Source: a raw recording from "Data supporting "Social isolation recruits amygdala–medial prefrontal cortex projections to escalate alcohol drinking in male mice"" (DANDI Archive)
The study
The authors image neurons of the basolateral amygdala or medial prefrontal cortex in male mice with a head-mounted miniscope, before or during social isolation, and ask how isolation and the amygdala-prefrontal pathway affect alcohol drinking and neural responses to alcohol and social contact.

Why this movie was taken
It is one of many recordings, an unselected excerpt that may be uneventful. A freely moving mouse (Cohort10-M5-2, P55), not yet isolated, does a cued task with 15% alcohol and water. One-photon imaging of the basolateral amygdala through a GRIN lens; GCaMP7f brightens when a neuron is active. Left: background-filtered fluorescence. Right: rise above each pixel's 25th percentile in this clip (a difference, not dF/F). 200 frames, 0 to 59.7 s, about 0.3 s apart, each averaging 3 raw frames. Cue light at 9.8 s (trial 3 of 30) signals about a minute of access to both bottles; water licks: 2, 23.6 to 23.8 s; alcohol licks: 16, 47.2 to 49.0 s. Contrast is fixed; motion and bleaching are uncorrected; the stored movie looks spatially band-pass filtered, so dark surrounds may be artefacts. Scale not recorded; the picture may be rotated or mirrored.

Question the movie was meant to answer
Does the activity of basolateral amygdala neurons change around the cue, water licks or alcohol licks, and if so, in which cells and when?

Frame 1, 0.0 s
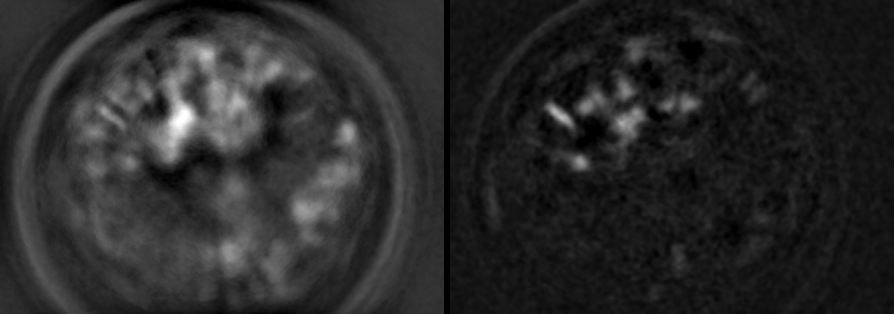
The neurons under this lens belong to the basolateral amygdala, where mostly glutamatergic principal cells, restrained by local GABAergic interneurons, link sensory cues to reward or threat and send that information to targets including prefrontal cortex. In other mice, principal cells as a population respond to reward retrieval and, after learning, to the predictive cue (PMC7529459), and single cells imaged through such lenses include some whose activity follows distance to food (PMC11316773). When a neuron fires, calcium enters and GCaMP7f brightens within a fraction of a second, then fades more slowly, so brief bursts can blur into one event at this sampling. The test ahead is whether the cue at 9.8 s, two water licks or a longer alcohol bout recruits particular cells.

Before any cue, the network is already active. Several soma-sized patches in the upper half of the field stand above their own low level, including a central cluster and a compact spot apart from it, while the group along the opposite flank is bright in the filtered view but shows almost no rise, so it is near its baseline. This is probably spontaneous or movement-related firing. The sharp oblique streak beside the active group is too straight for a soma; it could be a neuron's process, an elongated cell between dark vessels, or an edge. The faint crescents at the lens rim suggest a slight optical shift as well.

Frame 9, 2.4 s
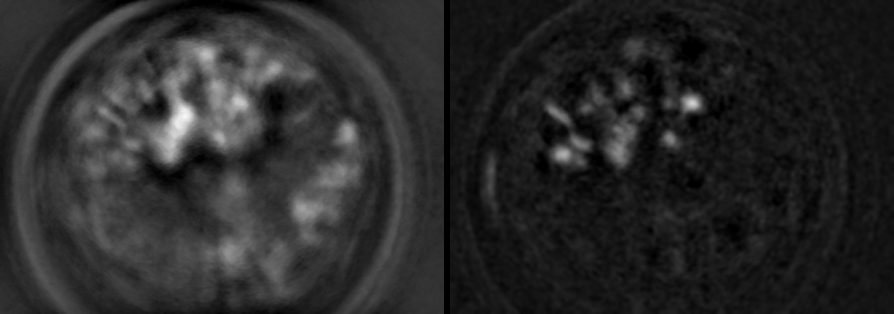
Still more than seven seconds before the cue, the active set changes: different basolateral amygdala neurons rise and decline on their own schedules instead of the network brightening together. A compact cell beside the central cluster climbs steadily from about 1.2 s to become one of the strongest signals, and a second, just below it, appears by 0.9 s and stays up. These probably reflect sustained or repeated spiking that loads GCaMP7f with calcium. On the other side of the cluster, the compact spot active at the start dims while its immediate neighbour brightens from 1.5 s. Cells in the upper part of the group fade slowly, as expected when firing slows and calcium is cleared. The central signal spreads downward because a cell at the cluster's lower tip rises from about 1.8 s.

The rim crescent persists and the streak gains an elongated companion, but the tissue shifts by only a small fraction of a cell's width. The lower-tip rise and the switch between neighbours, about one cell apart, are therefore firing rather than drift. This turnover is the background against which any cue response must be judged.

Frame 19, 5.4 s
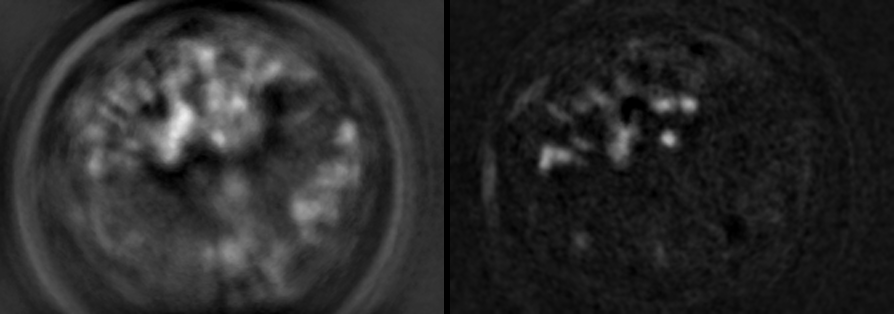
Still before the cue, basolateral amygdala neurons keep handing activity from cell to cell. The lower of the two compact cells beside the central cluster climbs to its peak near 3.9 s and then eases, while the upper one declines slowly from its earlier high. A third cell right next to the upper one, barely above its baseline at 2.4 s, brightens from 4.5 s and matches it by 5.4 s. On the opposite side of the cluster, the neuron that took over earlier fades as another just outside it rises, also becoming visible in the filtered view. Two faint patches appear in the lower field by 5.4 s. Staggered spontaneous or movement-linked bursts probably explain this.

Tissue movement also contributes: at 4.5 s a dark arc opens abruptly within the cluster as rings sharpen at the lens rim, so I would not read it as inhibition. The two newest cells appear with that shift, but keep brightening as the arc shrinks, which favours real calcium entry.

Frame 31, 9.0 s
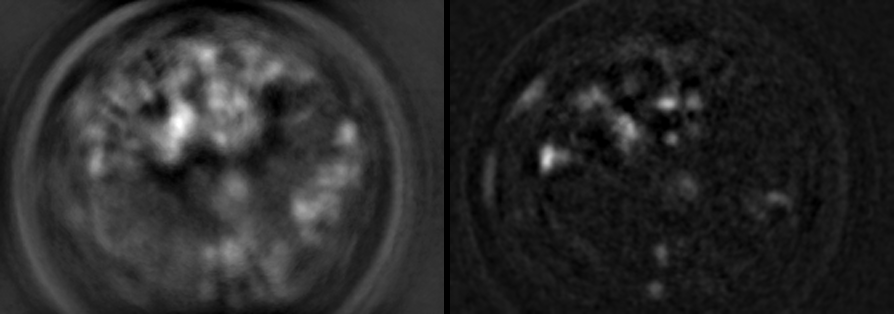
Just before the cue, basolateral amygdala activity shifts again and spreads to neurons outside the upper group. The outermost cell on the far side of the cluster climbs to a peak near 7.2 s and stays high, which probably means repeated spiking. The lower compact cell fades over about three seconds, as expected if firing has slowed and calcium is being cleared. Of the upper pair, the older cell also fades, while the newer one dips, then recovers from about 8.1 s to its highest level yet. A cell in the central cluster starts to climb at about 8.1 s too.

The quiet lower half now joins in, one cell at a time: a soft patch below the cluster, clear by about 6.3 s, probably a deeper, out-of-focus cell; a spot near the bottom, with a second beside it by 8.4 s; and part of the flank group, until now near baseline. All start before 9.8 s, so the light cannot have triggered them.

Rim crescents strengthen again at 8.4 to 9.0 s, so fine changes in the cluster's outline and the flank signal's late arc shape may partly reflect movement.

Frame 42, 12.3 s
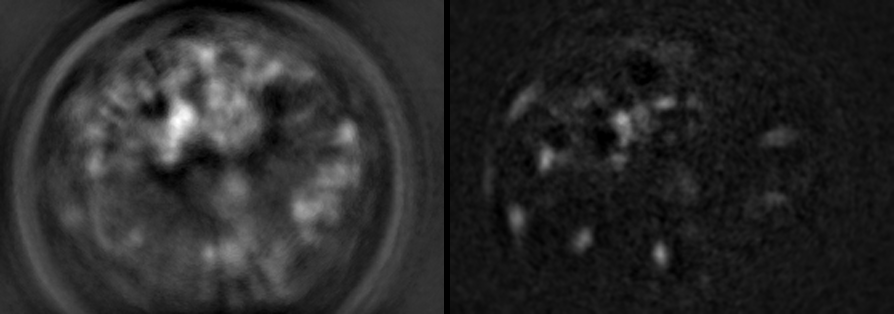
Across the cue at 9.8 s the basolateral amygdala does not light up as a whole; a few neurons join while earlier ones wind down. The best cue-response candidate is a cell in the lower field, on the outermost cell's side: barely detectable at 10.2 s, clear by 10.8 s, strongest around 11.1 to 11.7 s and also visible in the filtered view. Its delay fits a sensory or orienting response, but the same site rose faintly near 6 s without a cue, and one trial cannot separate a response from spontaneous firing. A cell nearer the rim starts later, at about 11.7 s, and is compact by 12.3 s.

The strongest signal, a cell in the central cluster, was already climbing well before the light and continues to about 10.8 s; the brighter cell near the bottom stepped up in the frame at 9.6 s, so the light did not start either. A dark gap and rim rings accompany the cluster's rise, but the tissue moves by only a small fraction of a cell's width, so firing explains most of it. The outermost cell and the upper pair fade, consistent with calcium clearance.

At 12.3 s an elongated patch appears above the flank group as the cluster's outline shifts again; whether it is firing or displacement is unclear.

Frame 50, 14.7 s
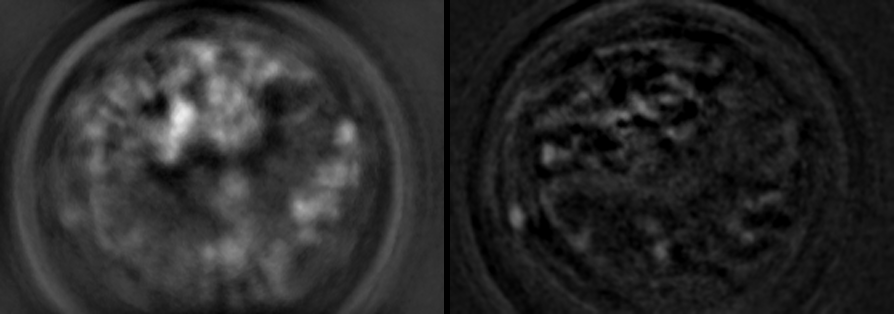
Between about 2.5 and 5 s after the cue, most of the recently active basolateral amygdala neurons wind down. The cue-response candidate in the lower field fades to about a third of its peak rise by 14.4 s, so its response, if it is one, lasts only a few seconds and does not persist while the bottles are available. The central cluster and the cell near the bottom also dim gradually, which fits slowed firing and calcium clearance. The cell nearer the rim and the compact one on the cluster's far side stay up longer, probably through continued spiking.

The patch above the flank group holds its place at 12.6 s, then fades within about a second, without a matching change across the field, so a brief calcium transient now seems likelier than displacement. A weak patch beside the flank group rises briefly around 12.9 s.

At 14.7 s paired bright and dark edges break out across the cluster, flank and rim together. That is tissue or lens movement, perhaps as the mouse moves, so the cluster's fragmentation is neither new firing nor inhibition.

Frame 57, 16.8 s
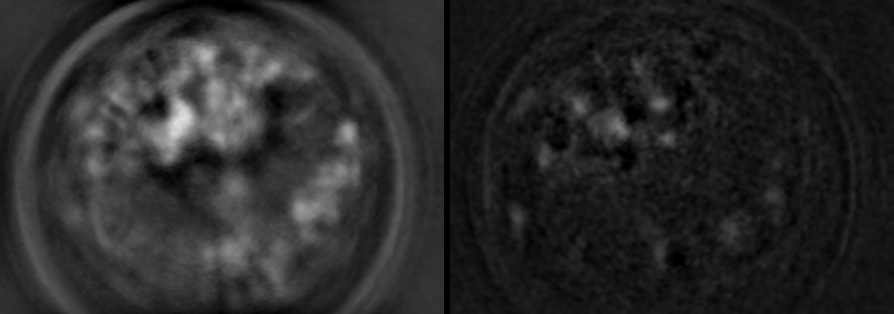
Five to seven seconds after the cue, with the first lick still almost seven seconds away, the basolateral amygdala shows another small turnover of active neurons rather than a network-wide response. Part of the central cluster rebuilds, gaining strength from about 15.6 s and becoming one rounded patch by 16.5 to 16.8 s. A smaller cell on its rimward side is visible from 15.0 s and grows more compact. Renewed spiking probably loads both with calcium.

Tissue movement eases at 15.0 s but returns at 15.6 to 16.2 s, with paired edges across cluster, flank and rim. The cluster's gain and its dark neighbours may therefore be partly displacement. However, the patch and two compact spots on its other side remain at 16.8 s after most edges subside, which favours some real activity. Faint flank patches also appear then, too briefly to judge.

The long-lasting compact cell on the cluster's far side dims from 16.2 s, and the rim and bottom cells fade too, consistent with calcium clearance.

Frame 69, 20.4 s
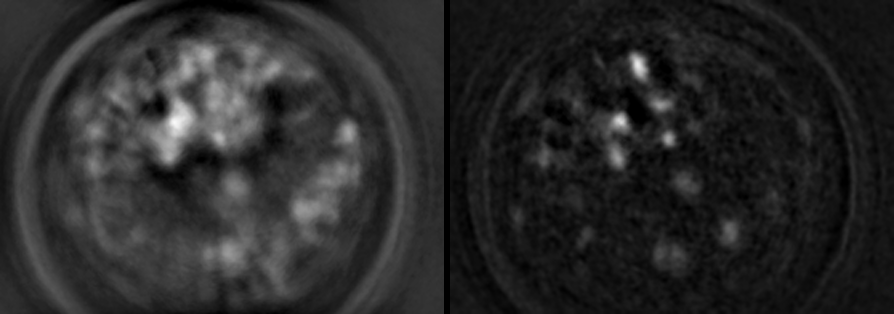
Basolateral amygdala neurons become more active again from 7 to 10.6 s after the cue, still without synchrony and more than three seconds before the first water lick. Approach to a bottle could drive this, but position is not shown and spontaneous firing is equally plausible. Several are cells seen before. The lower compact cell on the cluster's flank side, which peaked near 3.9 s, climbs again over about two seconds, peaks around 18.0 to 19.2 s, then declines, like a burst followed by calcium clearance. An elongated cell nearer the upper rim instead climbs gradually from about 17 s to become one of the strongest signals, suggesting sustained or repeated spiking.

The cluster's broad glow gives way by 20.4 s to the same bright cell that led around the cue, while the lower-tip cell just below it re-emerges from 19.2 s. In the lower half, a flank cell rises from about 17 s; soft patches near the bottom and below the cluster join at 19.8 to 20.4 s. A small spot near 19.2 s lies at the cue candidate's site, so that cell also rises without a cue.

Stronger rim arcs and a deepening dark gap at 20.4 s mean movement may sharpen the cluster's outline, but the elongated cell's steady position favours firing.

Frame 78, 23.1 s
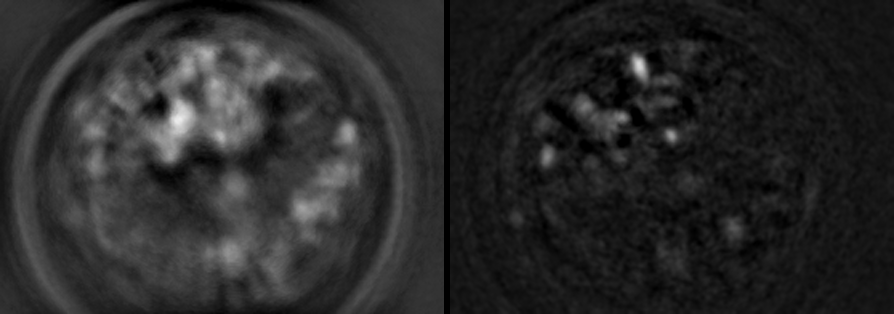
In the last three seconds before the first water lick, basolateral amygdala activity mostly subsides, with no shared build-up as licking approaches. The lower-tip cell below the central bright cell falls to less than half its peak by about 22.5 s, while the soft patches near the bottom and below the cluster ease only slowly. The central cell holds until about 22.2 s, then dims, while the flank cell declines from about 21.3 s. These staggered declines fit slowed firing and calcium clearance.

The elongated cell near the upper rim stays strongest throughout, easing only slightly, which suggests continued or repeated spiking. One clear rise lies near the rim, across the field from the flank group: faint at 20.4 s, it is bright by 21.0 s and persists. This is the outermost cell that had peaked before the cue, firing again. It precedes the first lick by over 2.5 s, so water contact cannot explain its onset, and its earlier activity makes an approach signal less specific.

A patch between it and the cluster grows steadily from 22.2 s. Dark bands and fragmented edges strengthen there by 23.1 s, but the shift is much smaller than a cell, so firing is likelier.

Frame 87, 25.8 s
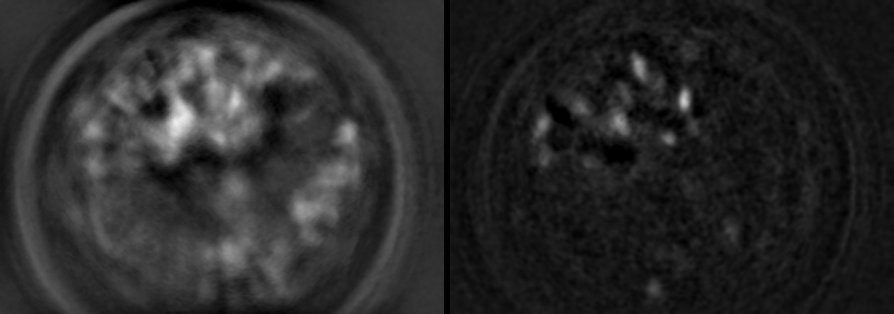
Two water licks bring no broad response from the basolateral amygdala; instead, a few neurons rise afterwards while others fade. The best lick-related candidate is a narrow cell on the flank-group side of the central cluster. It is first faint at 24.3 to 24.6 s, about half a second to a second after the licks, then climbs to one of the strongest signals by 25.8 s, when it also stands out in the filtered view. A small spot near the bottom jumps at about the same moment, peaks at 24.9 s and fades, a faster but weaker transient at a site that also flashed just before the cue. Either could reflect taste, swallowing or leaving the spout, but two licks cannot separate these from spontaneous firing.

A cell near the rim, just above the recurrent outermost cell, strengthens from 24.0 s and peaks near 25.2 s. It was already faintly visible before licking. The outermost cell fades, and the elongated upper-rim cell eases, consistent with slowing spiking and calcium clearance. The dark area below the cluster at 25.8 s lies at the lower-tip cell's site, so it may show that cell falling quieter than usual; this is not evidence that another neuron inhibits it.

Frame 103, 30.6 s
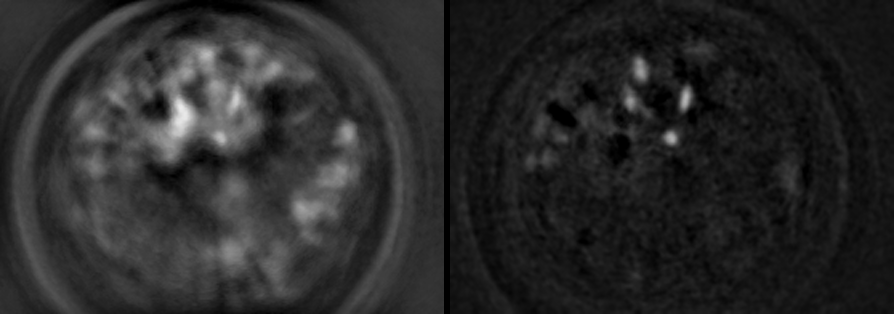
In the seven seconds after the water licks, activity in the basolateral amygdala narrows to a few persistent neurons, with the lower half almost silent. The narrow lick-related candidate peaks around 26.7 to 27.3 s, then declines slowly and is still visible at 30.6 s. GCaMP7f usually decays faster than this after a single burst, so the cell probably keeps firing at a falling rate. The compact cell just below it, weak at 25.8 s, follows slightly later, peaking near 27.0 to 28.5 s before easing. That cell also peaked near 3.9 and 18.9 s without licks, so its rise is not specific to drinking. Peaks more than three seconds after the last lick fit post-consumption behaviour or spontaneous firing at least as well as taste.

The central bright cell fades gradually after about 26 s, while a small cell between it and the elongated upper-rim cell emerges by 29.1 s and remains. The upper-rim cell itself drops to about half its 21 s peak by 27.9 s, then partly recovers. A far-side rim cell brightens from 26.1 s, peaks at 27.0 s, then fades. The dark area at the lower-tip cell's site deepens until 28.2 s, then shrinks; that cell is dimmer than before the cue, which fits reduced firing, but filtering could add to it and inhibition remains unproven.

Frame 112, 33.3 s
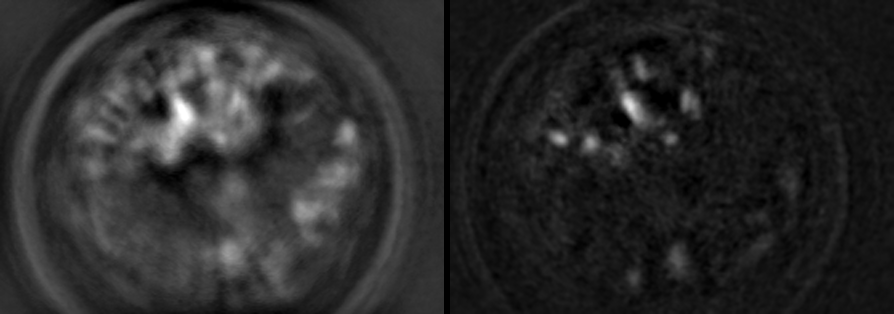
Eight to ten seconds after the water licks, and almost 14 s before any alcohol lick, the basolateral amygdala switches to a new set of active neurons, so lick contact explains this turnover poorly. Within the central cluster, a diffuse glow at 31.2 s condenses by 31.8 s into an elongated soma-sized patch that lengthens and becomes the strongest signal by 33.0 to 33.3 s, probably through repeated spiking of one or two adjoining cells. Two compact cells on the cluster's far side follow, the inner one from 31.8 s and the outer from 32.4 s. Near the bottom, silent until now, two patches emerge around 33.0 s.

Meanwhile the elongated upper-rim cell fades further, and the narrow lick-related candidate and the compact cell below it decline, consistent with calcium clearance. The older of the original upper pair reappears dimly beside the narrow cell from 31.2 s.

Two dark areas vanish between 32.4 and 33.0 s. They lie at the sites of the lower-tip cell and of the oblique streak, and both sites then keep brightening. No comparable tissue shift occurs, so these places are probably resuming activity from an unusually low level; a small focus change is not excluded.

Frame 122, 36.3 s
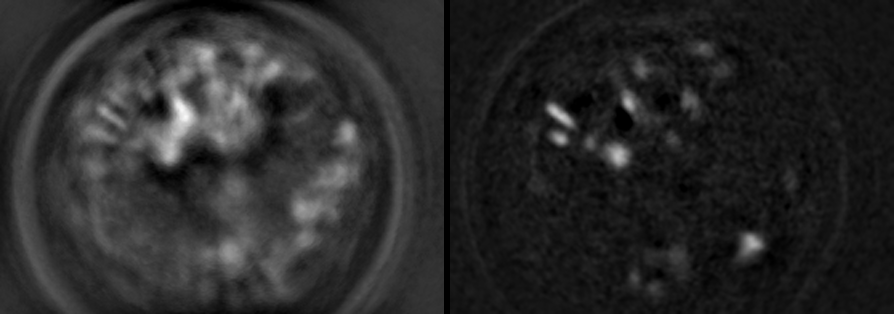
About 10 to 13 s after the water licks and 11 s before alcohol contact, basolateral amygdala activity passes to new neurons at different sites, with no external event to explain it. The lower-tip cell, faint at 33.3 s, climbs within about 1.5 s and stays bright, while a lower flank cell rises more gradually from 33.9 s and becomes one of the strongest signals. Such sustained rises suggest repeated spiking. The elongated central patch and the inner far-side cell fade, consistent with slowed firing and calcium clearance, while the outer one peaks at 34.5 s and then loses about a third of its signal.

A narrow oblique streak above that outer cell appears at 34.2 s and strengthens steadily, at the site of the streak seen in the first seconds. It matches one of several parallel stripes in the filtered view. Its change is far larger than the slight tissue shift could produce, so calcium in a process or an elongated cell is likelier than displacement.

The dark area beside the central patch deepens as that patch dims, so it is not simply the patch's filtering surround. It lies at the site of the cell that led around the cue, so reduced firing there is possible.

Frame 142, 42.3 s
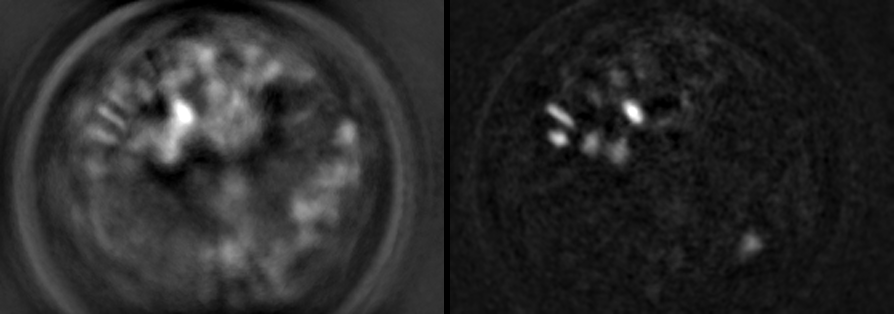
Between 13 and 19 s after the water licks, basolateral amygdala activity narrows to a small group in and beside the central cluster, while the lower half quiets. The lower-tip cell peaks around 37.5 to 39.0 s and then declines over several seconds; the lower flank cell, which peaks near 37 s, fades even more gradually, and the bottom patches disappear. These slow declines suggest that firing tapers off rather than stopping at once. The inner far-side cell, almost lost by 39.3 s, recovers by 40.2 s, probably with renewed spiking.

An elongated cell in the cluster then rises quickly, narrow at 41.4 s and the strongest signal by 42.3 s, also standing out in the filtered view. It starts about 6 s before alcohol contact and overlaps the patch that was bright near 32 s, so approach or spontaneous firing could explain it, but taste cannot. The adjacent dark area shrinks as it brightens.

The oblique streak peaks around 38.4 to 40.2 s while the compact cell below it dims, then the two reverse. Lateral displacement is too small to produce this; independent firing of two adjacent structures is likelier, perhaps exaggerated by the filter's dark surround, so it is not evidence of mutual inhibition.

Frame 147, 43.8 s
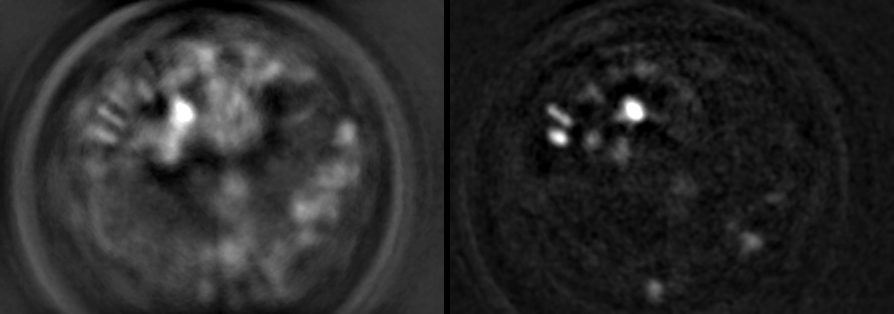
About 3.4 to 5 s before alcohol contact, one neuron increasingly dominates basolateral amygdala activity while most of its neighbours taper off. The elongated central cell keeps gaining signal and broadens into a rounded, soma-sized patch by 43.5 s; it now exceeds the display's range, so clipping adds to the rounding and hides its true peak. Its hold on one position favours continued or repeated spiking over displacement. This could accompany approach to the bottle, but the animal's behaviour is not shown and spontaneous firing remains possible.

The outer far-side cell strengthens to a peak near 43.2 s while the oblique streak beside it weakens, whereas the inner far-side and lower-tip cells dim slowly, consistent with declining firing and calcium clearance. A small spot near the bottom brightens from about 43.5 s and is clearer by 43.8 s. It is the cell that flashed just before the cue and again just after the water licks, so its firing recurs in different contexts.

The dark zone around the central cell deepens as that cell brightens and rim arcs return at 43.5 s, so filtering and movement explain it better than inhibition of neighbours.

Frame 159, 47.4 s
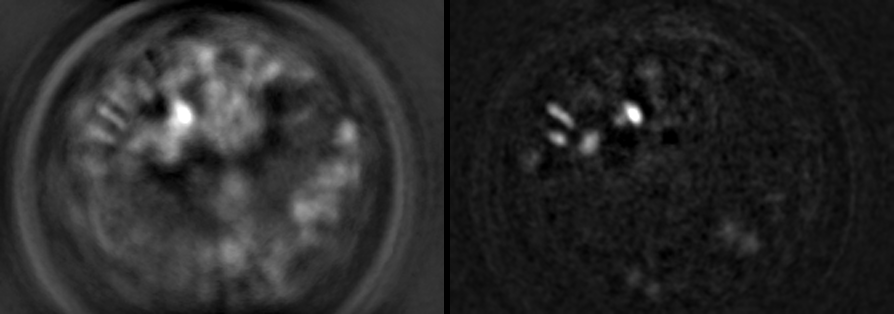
In the last 3.4 s before alcohol contact, basolateral amygdala activity stays confined to a few neurons, with no shared build-up toward the first lick at 47.2 s. The central cell remains strongest throughout, probably through continued spiking, but it does not ramp: it eases after about 44 s, recovers near 46.5 s, and is already declining when licking begins. A dimmer shoulder beside it, clearest around 45.0 s, lies at the site of the cluster cell that led around the cue, so it is probably that neighbour firing again. The inner far-side cell recovers from about 45.6 s, peaks near 46.5 s and stays up at 47.4 s. It starts well before contact, so approach or spontaneous firing could explain it, but taste cannot.

The outer far-side cell declines steadily and the lower-tip cell is nearly lost by about 46.8 s, consistent with calcium clearance. Two flank patches, the second clear from 44.4 s, and the bottom spot also fade. The dark zone below the central cell deepens as the lower-tip cell disappears, so reduced firing or filtering may contribute.

A faint patch near the far-side rim appears at 47.4 s, about 0.2 s after the first lick. It is at the site of the rim cell that peaked at 27.0 s, after the water licks: too early and brief to call alcohol-evoked.

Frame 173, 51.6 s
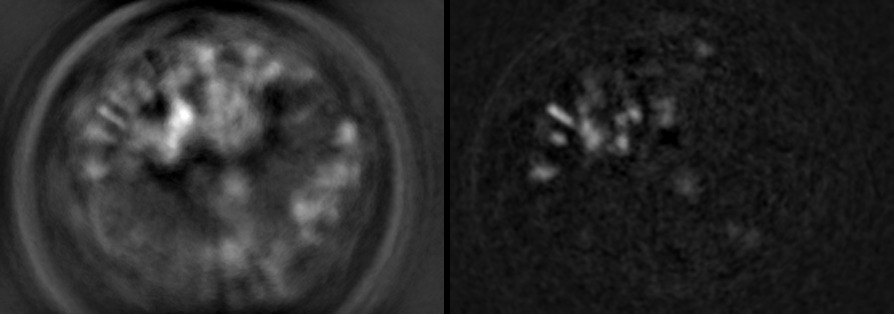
During alcohol drinking the basolateral amygdala recruits a small local group rather than responding as a whole. Near the far-side rim two neighbours rise in turn. The first, which had also risen after the water licks, peaks at 47.7 s; the second, about one cell away, starts at 47.7 s, is bright by 48.9 s, also standing out in the filtered view, and fades slowly after licking ends at 49.0 s. The second is now the best alcohol-linked candidate, because it made no comparable rise earlier. Two others share that pattern: a cell just above the inner far-side cell, from about 48.3 s with a peak near 49.6 s, and a small cell on the central cluster's flank side, from 48.3 s with a peak at 48.9 s. A patch above them rises from 47.4 s, but it also rose around the water licks. Taste, licking movements or reward could drive these cells, but one bout cannot separate them from spontaneous firing.

The central cell, strongest before contact, keeps declining through and after the bout. The dark zone at the lower-tip cell's site deepens even as the central cell dims, which weakens the filtering explanation and leaves reduced firing possible. It shrinks progressively and is gone by 51.6 s as that site brightens again, which fits resumed activity better than displacement.

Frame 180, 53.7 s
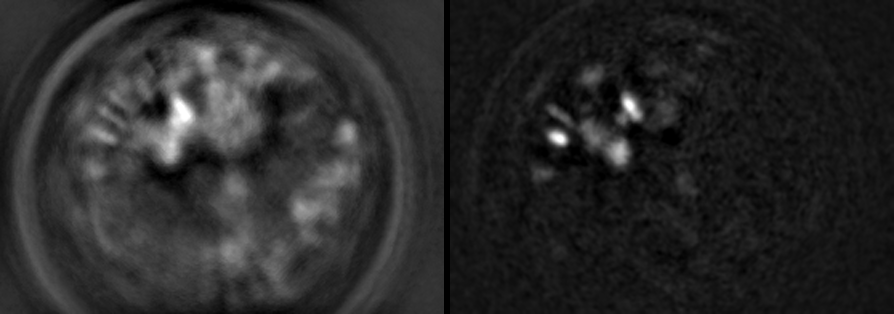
About 3 to 5 s after the last alcohol lick, basolateral amygdala activity concentrates again in a few cells in and beside the central cluster, too late to call a direct taste response. An elongated cell within the cluster, replacing two small spots, becomes distinct at 52.8 s and climbs to one of the strongest signals by 53.7 s, also standing out in the filtered view. It overlaps the cell that dominated before drinking but is centred slightly above it, so it may be an adjoining neuron. The lower-tip cell rises more gradually and holds, which suggests renewed spiking. A small patch above the cluster stays faint from 52.8 s. The far-side rim cell, the alcohol-linked candidate, keeps fading, so its response outlasts licking by only a few seconds.

The outer far-side cell brightens steadily from about 52 s as the oblique streak above it dims. The tissue shift is far too small to exchange signal between them, so two independently active structures are likelier, though the filter's dark surround may exaggerate the reversal. Rim arcs and dark gaps at 52.8 s mean movement may also sharpen the elongated cell's onset, but its continued rise as they ease favours calcium entry.

